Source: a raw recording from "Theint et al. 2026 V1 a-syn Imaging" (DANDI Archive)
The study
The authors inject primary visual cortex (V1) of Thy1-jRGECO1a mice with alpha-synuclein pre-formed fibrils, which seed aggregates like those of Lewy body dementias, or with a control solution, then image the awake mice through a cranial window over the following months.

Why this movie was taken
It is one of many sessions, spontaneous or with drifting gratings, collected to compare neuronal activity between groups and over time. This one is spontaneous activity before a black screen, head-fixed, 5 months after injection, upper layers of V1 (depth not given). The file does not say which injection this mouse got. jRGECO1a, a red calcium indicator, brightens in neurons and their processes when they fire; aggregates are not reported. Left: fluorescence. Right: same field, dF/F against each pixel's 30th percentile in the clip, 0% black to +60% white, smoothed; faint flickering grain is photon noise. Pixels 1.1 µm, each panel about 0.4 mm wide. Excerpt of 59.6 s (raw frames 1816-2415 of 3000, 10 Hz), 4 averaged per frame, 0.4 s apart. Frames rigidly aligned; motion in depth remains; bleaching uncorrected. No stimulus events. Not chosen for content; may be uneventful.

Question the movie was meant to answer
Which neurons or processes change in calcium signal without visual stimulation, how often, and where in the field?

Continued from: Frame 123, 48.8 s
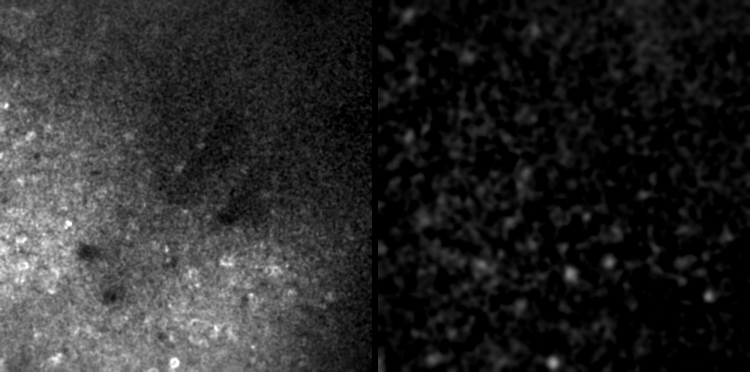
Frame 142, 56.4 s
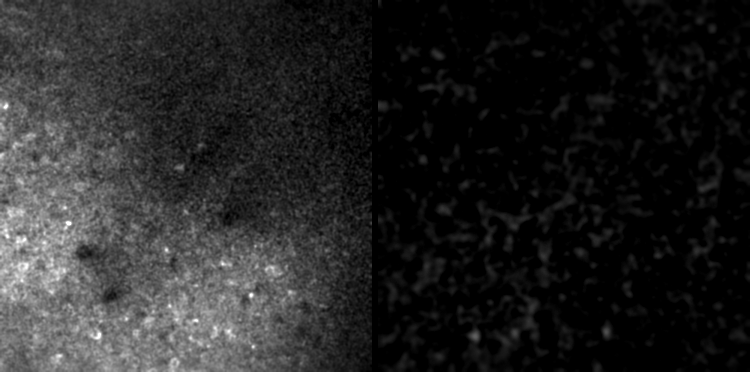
Pyramidal neurons fire in small groups whose membership keeps changing, with one lower-edge neuron staying active through several of them. At 49.6 s a lateral neuron saturates the dF/F scale, with weaker cells at the lower edge; one of these is active alone against a low background at 50.0 s. A cell on the far side near the border fires at 50.8 s, and by 51.2 s one nearer the middle of that border takes over.

From 51.6 s a lower-edge neuron begins a raised signal that holds for about two seconds, too long for one burst with this fast indicator, so it must spike repeatedly. The lateral neuron of 49.6 s fires again at 52.4 s. At 52.8 s lateral neuropil rises with several compact signals, including a pair in poorly labelled tissue, while the far side stays low, and at 53.2 s two lateral somata are very bright. Shared local input is likely, although the lateral tissue pattern shifts briefly at 52.8 s and may reveal some cells. By 54.0 s these two are quiet and four lower-zone cells stand out against a falling background.

At 54.4 s the field is about 7% below its median and no soma stands out; dots and pattern hold, so this looks like real quiet. After a brief field-wide return from 55.2 s, with an upper lateral cell active, most tissue is slightly below its median at 56.4 s, with two weak lower-edge signals.

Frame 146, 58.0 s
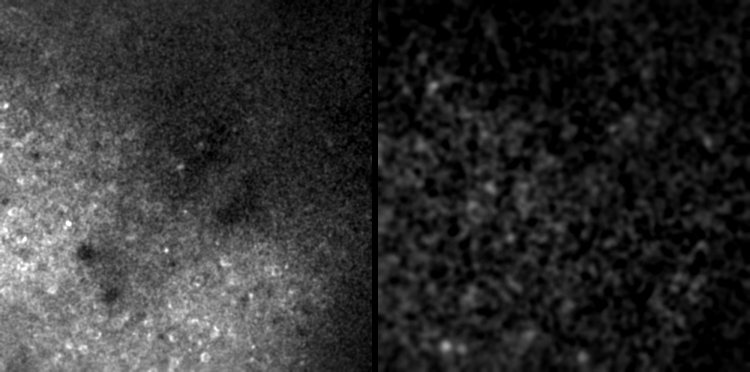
Pyramidal neurons show no strong burst as the neuropil passes through another low and recovers. Both weak lower-edge signals from 56.4 s are gone by 56.8 s, when diffuse fluorescence is at its lowest, about 9% below the median in all parts of the field. One of those somata keeps its outline, as expected when its calcium is cleared.

Most tissue, including poorly labelled areas, recovers between 57.2 and 57.6 s. The pattern of rings and vessels is the same before, during and after, and the dots in the dim region persist, so the cycle fits a shared fall and return of neuropil calcium better than displacement; the dots here are too noisy to exclude a change in light on their own. Few somata are active in the low, which supports reduced drive to the area. A further mild rise at 58.0 s is stronger laterally and weak on the far side, consistent with input reaching part of the field.

A small upper lateral cell is raised at both 57.6 and 58.0 s, at the site active at 55.2 s, making it a fair firing candidate. A pair and another ring-shaped soma at the lower edge brighten at 58.0 s; one of the pair lies where a neuron fired from 51.6 to about 53.6 s, so renewed firing is likely.

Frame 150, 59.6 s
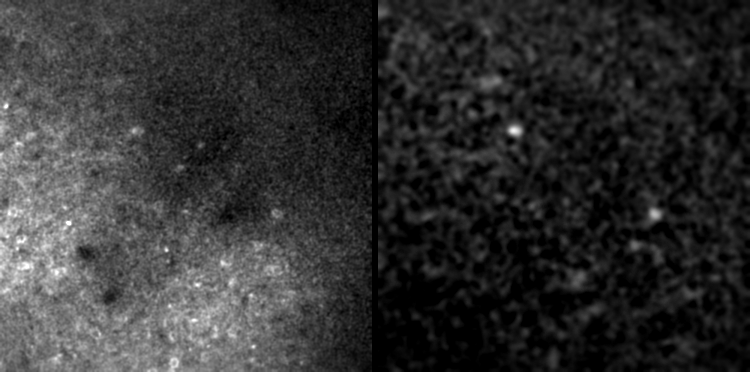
Pyramidal neurons end the clip as they began, firing singly or in small changing groups. The lower-edge pair and ring from 58.0 s fade by 58.4 s, as brief bursts would with this fast indicator, while other lower-edge cells take over weakly. A lateral soma, faint at 58.4 s, is bright at 58.8 and 59.2 s and gone by 59.6 s. This fits a brief burst, at a site that also fired at 39.2 and 53.2 s.

A cell at the dim region's upper border climbs from 58.8 to 59.6 s, suggesting repeated spikes adding calcium faster than it is removed. Its signal changes from elongated to compact, so a neighbour may contribute at first. At 59.6 s a ring-shaped soma flares on the far side of the dim region while rings below it stay visible. It is the soma that fired strongly at 15.2 s, which makes a second burst more likely than refocusing.

Neuropil rises in the upper tissue, including poorly labelled areas, as the lower zone falls slightly, with dots and ring pattern stable, so shared input has probably shifted across the field. Over the clip, few somata fire at once, but neuropil calcium rises and falls together across the whole field.

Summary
Mainly excitatory pyramidal neurons in upper V1 carry ongoing activity without a visual stimulus. Spikes admit calcium, jRGECO1a brightens, and the signal fades as calcium is cleared, halving in about 0.11 to 0.18 s in these mice (PMC6181368). Through the clip, neurons fired singly or in small, changing groups. Strong somatic signals appeared below the vessel gaps (5.2 and 15.2 s), beside them and at the dim region's border (20.4 s), beyond them and at the lateral edge (26.8 s), in the lower zone (37.6 s), and at the lower edge (43.2 s). Most lasted under a second, but one lower-edge neuron stayed active from 29.2 to about 32.8 s. Scattered cells overlapped at 18.4 s, a far-side group at 34.8 s and a lateral group at 48.0 s.

Diffuse neuropil fluorescence also rose and fell together across the field, from about 9% above its median (2.4 s) to about 10% below it (4.4, 25.2 and 28.4 s), with other lows near 13, 19.6 and 56.8 s. Compact dots kept their brightness through the lows and the ring pattern was unchanged, so shared neuropil calcium explains these swings better than depth movement, blood absorption or laser power. Real tissue displacement was clearest at 25.6 to 27.2 s.

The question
The movie answers partly. Somatic changes were mostly in the well-labelled lateral and lower tissue and along the dim region's border, with fewer in poorly labelled tissue, where detection is weaker. Of 86 sites with a strong transient, 28 showed more than one. Clear repeaters are the lateral-edge neuron (0.4, 9.2, 14.0 and 33.6 s), the one below the vessel gaps (5.2 and 15.2 s), the one beside them (7.6, 20.4 and 24.4 s), a border neuron (1.6, 18.0 and 20.4 s), a ring by the dim region (35.6, 38.4, 45.6 and 47.6 s) and a soma beyond it (15.2 and 59.6 s). Sampling at 0.4 s and small movements limit rates. No dendrite or axon was securely identified, but the neuropil as a whole changed repeatedly. The clip cannot show an effect of alpha-synuclein.

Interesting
1. Neuropil lows coincided with somatic quiet: about one strongly active soma per frame in the dimmest fifth of frames, against two or three in the others. This could be a fluctuating cortical state, as V1 neuropil is coherent over at least 200 µm (PMC5519560). Two recordings from other mice and another from this mouse show smaller or similar field-wide swings. I am fairly confident of the neuropil reading, not of its cause. Pupil and running measurements with a calcium-insensitive second label would test it.

2. One lower-edge neuron stayed raised for more than three seconds. This could reflect repeated spiking during a brief change in state, or unusually slow calcium clearance. I am fairly confident the signal is real, but not of its cause. Targeted electrical recording with calcium imaging could separate these.

3. Several compact bright dots persist from the first to the last frame and do not follow the neuropil. They may be indicator held in lysosomes, reported for jRGECO1a in these mice (PMC6181368) and in LAMP-1-positive puncta (PMC4846379), or autofluorescent lipofuscin; persistence is clear, identity uncertain. Lysosomal staining, emission spectra and comparison with indicator-negative mice would tell. Nothing here identifies them as aggregates.

